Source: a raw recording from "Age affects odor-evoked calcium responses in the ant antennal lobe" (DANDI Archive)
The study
The authors use volumetric two-photon calcium imaging of the antennal lobe in living clonal raider ants (Ooceraea biroi) to ask whether odour coding differs between young, nurse-like ants (about two weeks old) and older, forager-like ants (about two months old). Ants received five general odorants, two alarm pheromones or paraffin oil solvent.

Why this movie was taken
It is one of many recordings in that comparison, not chosen for what it shows. A 20-day-old worker of the young group was given 48% 4-methyl-3-heptanol, an alarm pheromone, triggered from 2.4 to 7.4 s. GCaMP6s in Orco-positive olfactory sensory neurons reports calcium in their axons in the glomeruli. Right antennal lobe; up is lateral, right anterior. Top row: mean of 4 planes 25-70 µm deep; bottom: mean of 4 planes 85-130 µm deep. Left: fluorescence, contrast fixed per row. Right: dF/F against the first 3 volumes (dark grey none, brighter a rise, black a fall). 40 volumes, 1.21 s apart, 0 to 47.18 s; 0.385 µm per pixel. Only 8 of 33 planes are used, so some glomeruli are missed. Planes are aligned in x and y only: depth shifts can cause flicker or mottling, and bleaching slow dimming; neither is corrected.

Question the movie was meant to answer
Does calcium in the glomeruli change around the odour stimulus, and if so where, when and in which direction?

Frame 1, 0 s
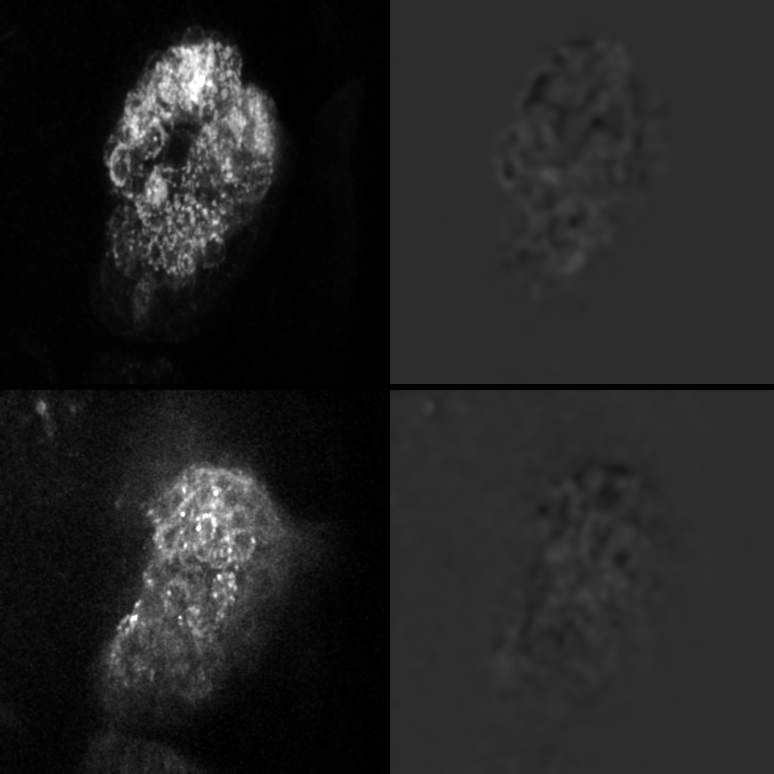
The right antennal lobe is the first relay for smell in the ant brain, and here it is at rest before any odour arrives. Sensory neurons in the antenna each typically express one odorant receptor together with the co-receptor Orco. In insects generally, axons of neurons sharing a receptor converge on one glomerulus, where they contact projection neurons and local interneurons. Odour opens the receptor-Orco channel, the neuron spikes, and calcium enters its terminals; GCaMP6s reports that presynaptic input, not the output of the lobe. This ant species has around 500 glomeruli, so an alarm pheromone could engage a small, dedicated set or a broad one.

The resting GCaMP6s signal already outlines the anatomy: labelled axons form rims around several glomeruli and dense puncta within others, packed around a dim core in the superficial planes that probably holds few Orco-positive terminals. Brightness differs between regions, which may reflect axon density, expression, depth or resting calcium. The dF/F shows only weak, fine mottling in both depth ranges, with no glomerulus standing out. Because this volume belongs to its own baseline, near-zero values are expected; the mottling is probably slight movement or noise. The pheromone is due at 2.4 s.

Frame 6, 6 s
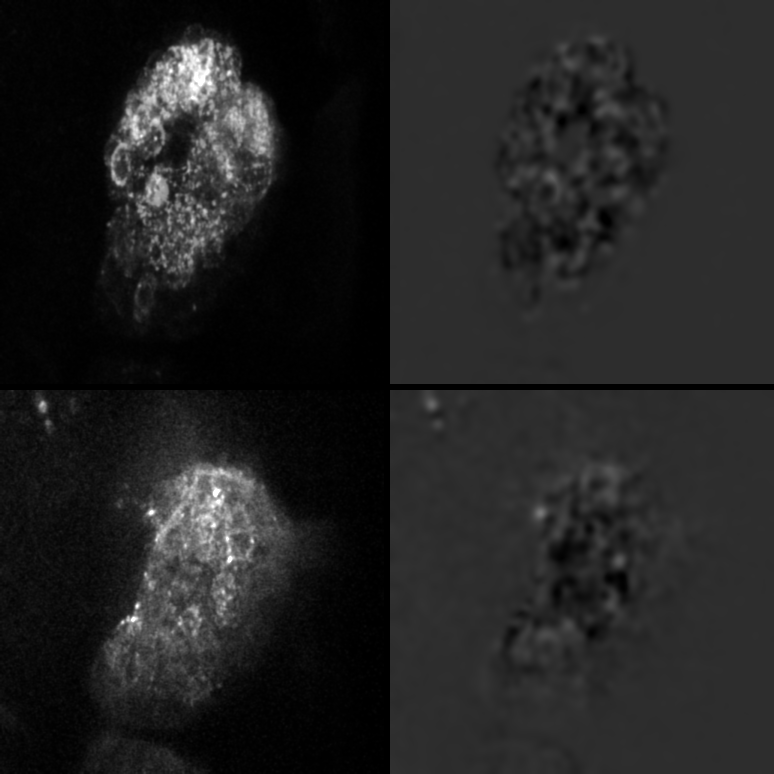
About 3.6 s into the odour command, the sensory axons show no calcium rise that clearly stands out. Rises and falls are interleaved across both depth ranges, and the superficial lobe was already almost as mottled at 1 s, before the odour. In the deep planes, ringed glomeruli lose their outlines, while a ringed glomerulus at the posterior-medial edge of the superficial planes becomes sharper. Spots outside the lobe change too. Together these suggest that the tissue is shifting in depth, perhaps through muscle or haemolymph movement, so the dark patches need not mean inhibition.

The compact glomerulus medial to the dim core brightens along one edge at 4 and 6 s, less at 5 s, but its total fluorescence stays within about 3% of baseline, so its terminals have probably not gained calcium as a whole. The lobe is clearly not broadly recruited. That fits earlier work in this species, in which alarm pheromones activate few glomeruli, but the odour reaches the antenna with some delay and a response may still be to come, or lie in unsampled planes.

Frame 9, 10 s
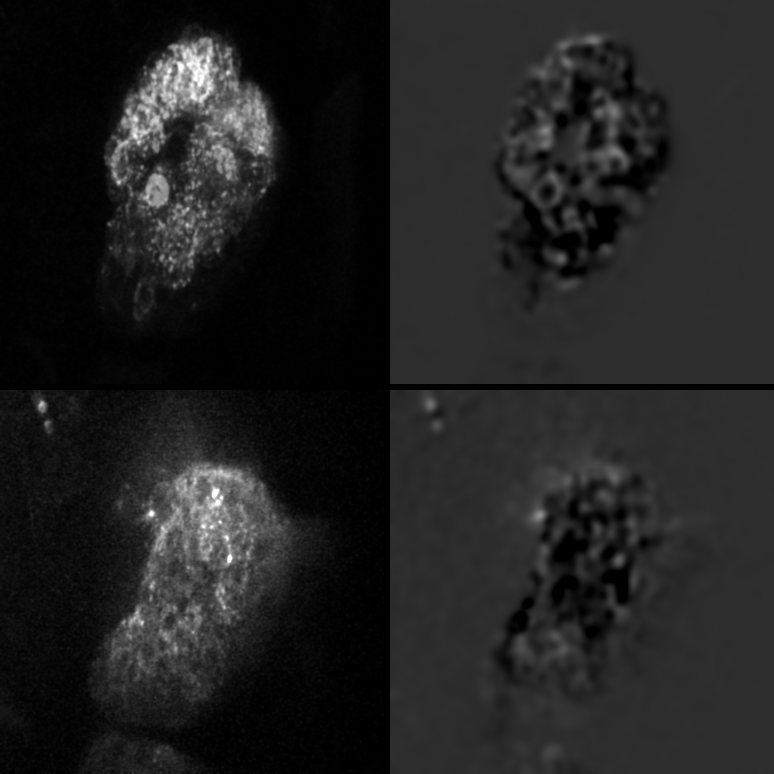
By 10 s two things happen together: the antennal lobe moves in depth, and a small patch of sensory axons at the anterior edge of the deep planes begins to brighten. From 6 to 8 s, through the end of the odour command, the axons hold almost the same pattern. Then both depth ranges change: two ringed glomeruli posterior to the dim core lose their rims, another glomerulus becomes outlined on the core's anterior side, and bright puncta along the posterior edge of the deep planes fade. Axon terminals cannot rearrange in about a second, so different tissue has probably entered the sampled planes. The ant may have moved, perhaps in reaction to the alarm odour, but this frame cannot show that.

The anterior patch lies midway between the lateral and medial ends of the deep lobe, against a punctate glomerulus. It was flat through 8 s and is now about 17% above baseline. Calcium entering its terminals would do this, but a first rise that coincides with a depth shift cannot yet be told from new tissue. The compact superficial glomerulus medial to the core has a raised rim and a fallen centre with little net change, as an altered cross-section would give. The medial darkening is likewise poor evidence for inhibition.

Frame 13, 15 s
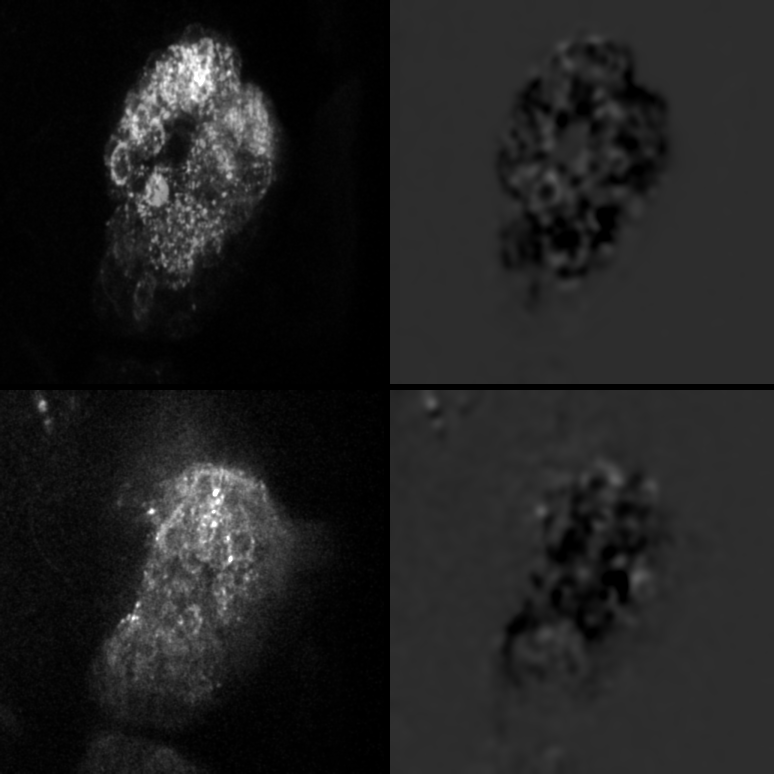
A small patch of sensory axons at the anterior edge of the deep lobe keeps gaining calcium while the lobe slides partly back toward its starting depth, which makes a real, late odour response likely. The patch, roughly 10 µm across and probably one glomerulus or part of one, climbs from about 24% above baseline at 11 s to about 40% by 13 s. At 15 s, when the surrounding deep structure is again closer to its starting appearance, it is still about 37% up. New tissue entering the plane should have left again with the return. Because the rise outlasts the odour command by some 7 s, the pheromone may reach the antenna late or linger there, or calcium may stay high after it clears.

Elsewhere the changes follow position. From 12 s the two ringed glomeruli posterior to the dim core begin to regain their rims, which are clear by 15 s, while the glomerulus outlined on the core's anterior side fades. The compact glomerulus medial to the core loses much of its raised rim without any net rise. Falls now outnumber rises, especially medially, probably from incomplete return plus some bleaching; inhibition is not needed to explain them.

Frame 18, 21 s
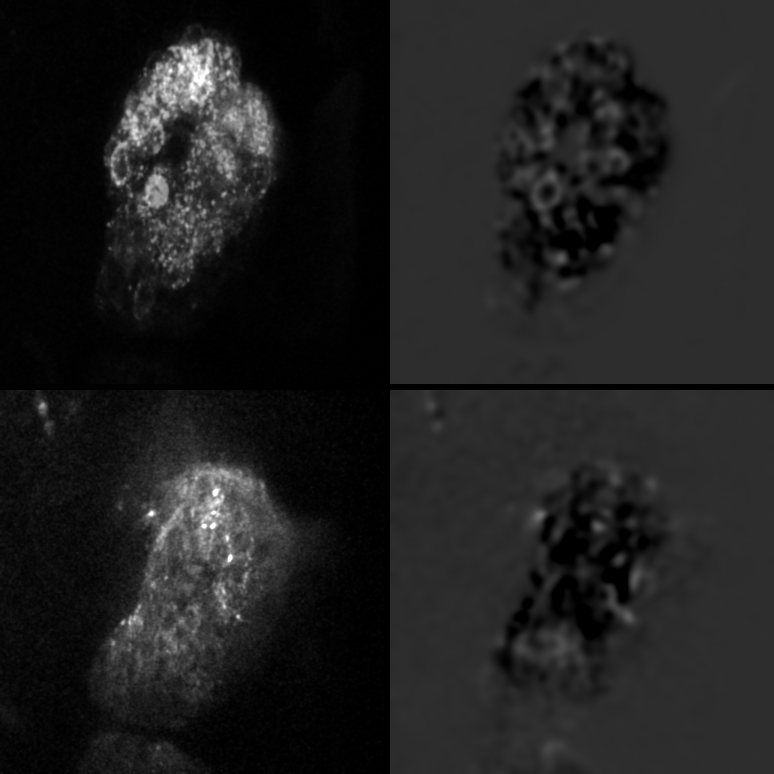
Calcium in the patch of sensory axons at the anterior edge of the deep lobe reaches its peak, about 45 to 50% above baseline at 16 to 18 s, and begins to ease to about 37% by 21 s. The patch stays single and local while the deep lobe around it is about 12 to 15% dimmer than at the start, which fits recruitment of one glomerulus, or part of one, rather than a general change in excitability. GCaMP6s itself decays within a few seconds, so a plateau this long probably means that the receptors keep being driven or that terminal calcium clears slowly.

The lobe meanwhile slips partly away from its starting depth again, mainly between 15 and 16 s. In the deep planes, ringed glomeruli on the anterior side lose their outlines, and in the superficial planes the compact glomerulus medial to the dim core regains its raised rim around a fallen centre. A bright punctum just medial to the responding patch also appears from 17 s, but jumps with tissue position. The faint, diffuse rise in the medial part of the deep lobe drops at 15 s and returns at 16 s, no stronger than it was at 7 to 11 s, so it too follows position. The persistent falls probably combine displacement with bleaching and give no good evidence of inhibition.

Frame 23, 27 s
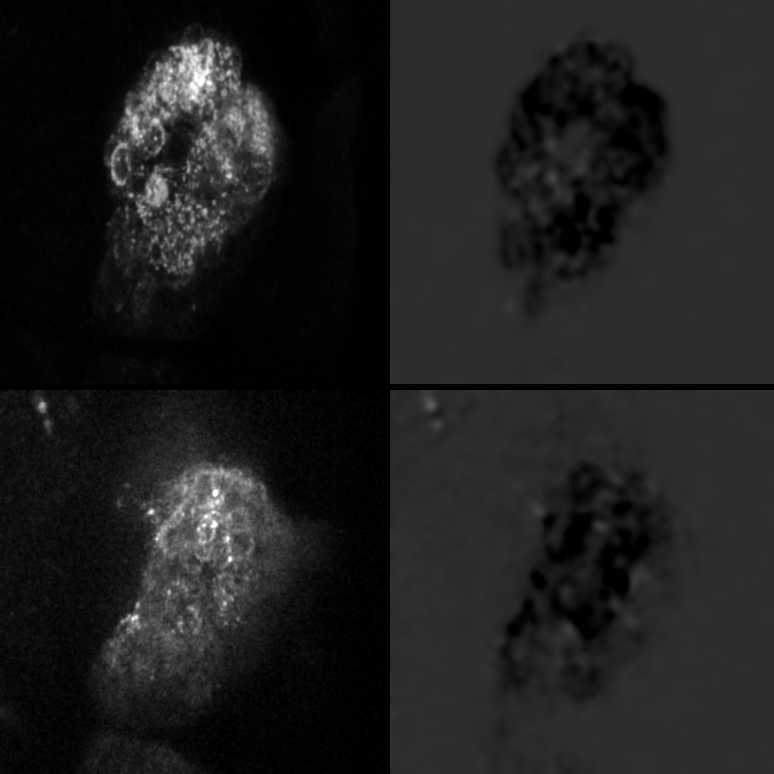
The calcium signal in the deep anterior patch of sensory axons decays, as the antennal lobe moves back toward its starting depth. The patch falls from about 37% above baseline at 21 s to about 30% at 22 to 23 s, around 20% at 24 to 25 s, and about 9% by 27 s. A small wobble is superimposed, so depth modulates it, but the underlying decline is smooth over many volumes, as slow clearance of odour or terminal calcium would give.

Other structures follow position instead. At 27 s both depth ranges change together: ringed glomeruli regain their outlines in the lateral part of the deep planes, and the two ringed glomeruli posterior to the dim core sharpen. In the same step the compact glomerulus medial to the core loses its raised rim, which had weakened at 24 s and partly recovered at 25 s. The faint medial rise in the deep lobe also disappears as the tissue returns.

With most rises gone, falls remain across much of the lobe. Both depth ranges are now about 17% dimmer than at the start, a gradual loss that points mainly to bleaching, with incomplete return added; nothing here requires inhibition.

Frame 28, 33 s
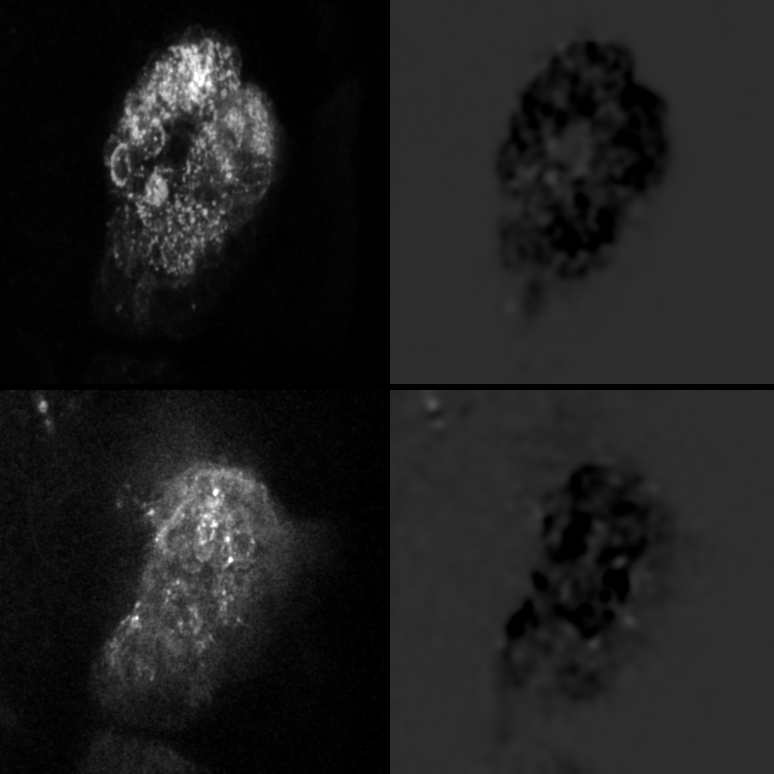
The deep anterior patch of sensory axons finishes its decay: it is about 15% above baseline at 28 s, 5 to 9% at 29 to 30 s, and back near baseline at 31 to 33 s. Its odour-related calcium has thus largely cleared some 25 s after the command ended. Because the rest of the lobe has dimmed, a small residue above its neighbours may remain.

The lobe itself wobbles around a depth close to its starting position. The compact glomerulus medial to the dim core regains its raised rim and fallen centre at 28 s, loses them at 29 s, shows them again at 30 s and keeps only a trace by 31 to 33 s, with mottling across the superficial lobe strengthening and weakening in step. GCaMP6s signals usually decay too slowly to vanish so completely in one volume, so this rim reports movement, unlike the gradual decline of the deep patch.

At 29 s the superficial mottling almost disappears, probably because the tissue is best aligned with its baseline, yet the lobe is about 19% dimmer. Such a loss, spread across all regions and accumulating gradually, is mostly what bleaching would give; the discrete dark patches along the posterior edge of the deep lobe suggest residual displacement too.

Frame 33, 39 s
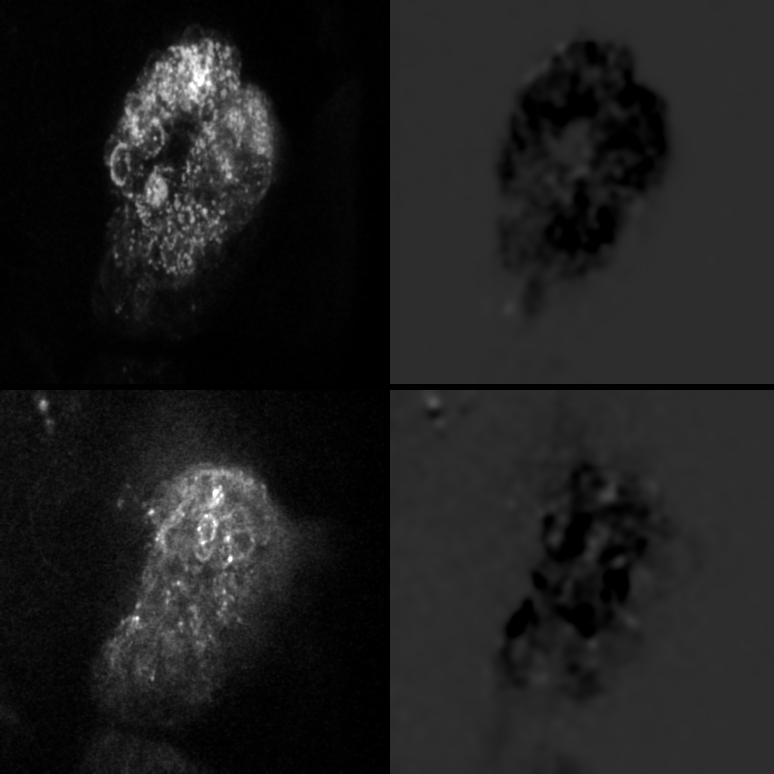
The antennal lobe makes another brief excursion in depth and settles again, with no calcium change that can be tied to the pheromone more than 25 s after the command ended. In the superficial planes, the compact glomerulus medial to the dim core shows its raised rim and fallen centre strongly at 35 s, amid mottling across the lobe. The rim weakens at 36 to 38 s and is gone by 39 s. This repeats the pattern already linked to tissue position.

In the deep planes, a pair of adjoining glomerular rings in the lateral part sharpens from about 36 s and stays outlined at 39 s. The two depths therefore do not move in perfect step, perhaps because planes are scanned one after another or the tissue tilts slightly.

With mottling low again at 39 s, anterior and medial falls persist in the axon terminals. Bleaching plus residual displacement remains the likeliest cause; reduced resting calcium cannot be excluded.

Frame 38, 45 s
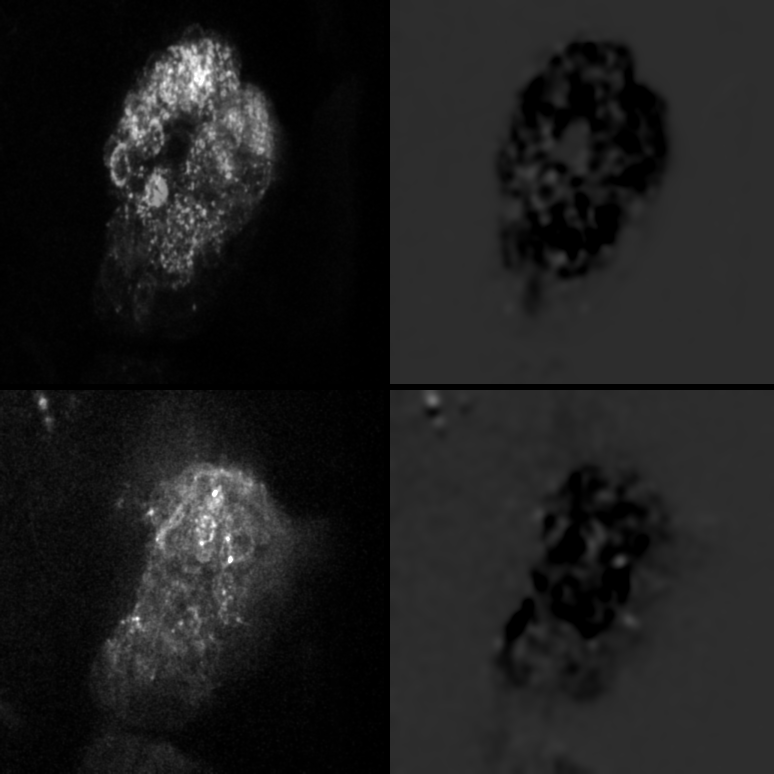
The antennal lobe slips away from its starting depth once more, and this time the sensory axons add no calcium rise. At 44 s the deep planes are displaced about as far as they were at 10 to 22 s and look much as they did then, yet the anterior patch that brightened in that period stays at baseline. Depth movement alone therefore does not reproduce that rise, which strengthens the reading that it was a response to the pheromone.

The axons keep nearly the same pattern to 40 s. In the superficial planes, the compact glomerulus medial to the dim core regains a faint raised rim around a low centre at 42 s, weakens at 44 s and shows it again at 45 s, while the two ringed glomeruli posterior to the core lose rim sharpness. In the deep planes, the lateral pair of rings begins to blur at 41 s, breaks into puncta by 44 s and only partly recovers at 45 s. The faint medial rise and a bright punctum near the anterior edge also return at 44 s, as expected of structures that follow position. The two depths are again out of step.

Falls widen in both depth ranges. Bleaching is gradual, so these uneven changes point mainly to displacement added to it; they are poor evidence for inhibition.

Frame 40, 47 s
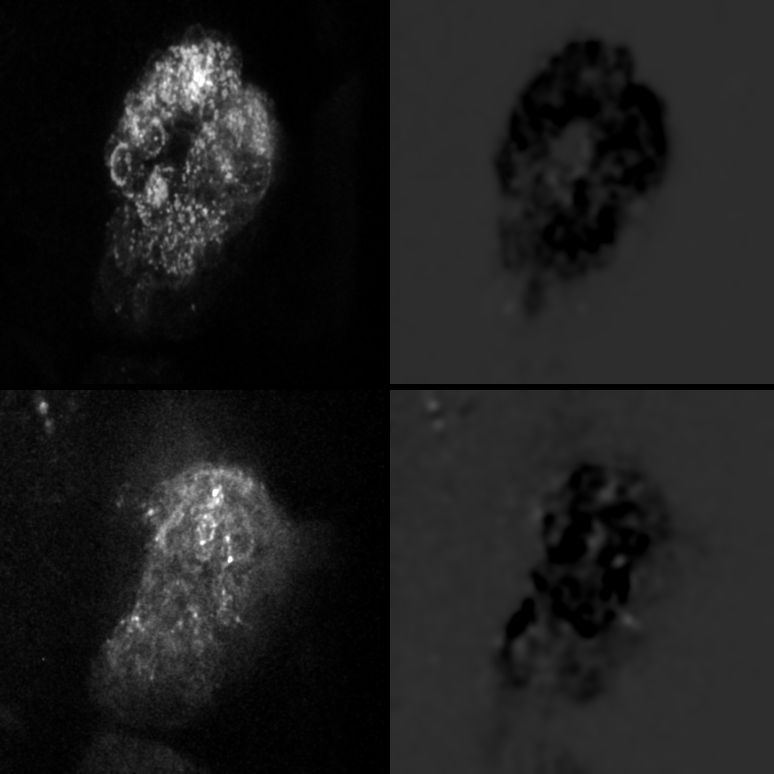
The antennal lobe settles back toward its starting depth, and the recording ends with its sensory axons near or below their resting fluorescence. The deep anterior patch that gained calcium after the odour is now about 5 to 8% below its starting level, less dimmed than the lobe around it. By 46 s the compact glomerulus medial to the dim core loses its raised rim and low centre, and by 47 s the two ringed glomeruli posterior to the core are sharper, repeating the link to tissue position. The deep planes barely follow: their dark patches persist, including along the posterior edge.

With the superficial mottling smoothed out, falls remain. Both depth ranges have lost about 20% of their fluorescence, somewhat more anteriorly and medially, and the dim core has lost about as much. A gradual loss shared by all regions is mainly bleaching; a small drop in resting calcium cannot be excluded, but no fall is locked to the odour.

This trial therefore fits sparse coding of the alarm pheromone: one small late rise and no broad recruitment in the sampled planes. Earlier work in this species found few responding glomeruli, and others could lie in the 25 unused planes or be hidden by movement.

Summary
The antennal lobe receives Orco-positive sensory axons from the antenna. In insects generally, axons sharing a receptor converge on one glomerulus, and odour-driven spikes bring calcium into their terminals, reported here by GCaMP6s. At 0 s the resting axons outline ringed and punctate glomeruli around a dim core. During the odour command (2.4 to 7.4 s) no glomerulus clearly brightens as a whole. At 10 s a patch of axons about 10 µm across, at the anterior edge of the deep planes, begins to brighten. It peaks about 45 to 50% above baseline at 16 to 18 s and decays smoothly to baseline by about 31 to 33 s. Meanwhile the lobe moves in depth: at 10 s rings posterior to the core lose their rims and a compact medial glomerulus shows a raised rim around a fallen centre. These structures mostly return by 15 s, shift at 15 to 16 s, return by 27 s, and wobble again at 28, 30, 35 and 42 to 45 s. Both depth ranges dim gradually by about 20%, probably mostly by bleaching.

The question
Yes, probably, in one place. Calcium rises in a single small patch at the anterior edge of the deep lobe, first seen 7 s after the command began, and it outlasts the command by some 20 s. Three findings favour a response over movement. The rise persists at 15 s when the tissue partly returns; it is absent at 44 s when the deep planes are displaced again in much the same way; and in a second trial of the same ant and odour, with less movement, a patch in nearly the same place rises from the same time to about 50% and decays over a similar period. The wobble still modulates its size, and a solvent trial in this ant would be needed to prove it is the pheromone. No superficial glomerulus responds convincingly: the compact medial glomerulus has no net rise, and its rim follows tissue position. There is no broad recruitment and no fall locked to the odour. Weak responses could be masked by movement or lie in the 25 unused planes.

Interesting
1. The rise is late and long. A trial of the related pheromone 4-methyl-3-heptanone in the same ant raises calcium in a glomerulus about 10 µm away by 5 to 6 s, so the calcium reporter itself is not that slow. The alcohol may arrive later or at lower concentration, or its receptor may need a higher dose. Moderate confidence in the delay, low in its cause; test by measuring odour at the antenna and varying the dose.

2. The largest superficial depth excursion begins in the same volume as the calcium rise. It could be a motor reaction to sensing the alarm pheromone, but similar excursions recur later and the second trial shows the rise with little movement, so confidence is low. Test by filming the antennae and body during imaging, comparing pheromone and solvent trials.

3. The two alarm pheromones appear to engage adjoining parts of the deep anterior lobe in this ant. They may be neighbouring glomeruli or two sections of one, since depth differs between trials. Low confidence; test with continuous stacks and alternating odours in one alignment.

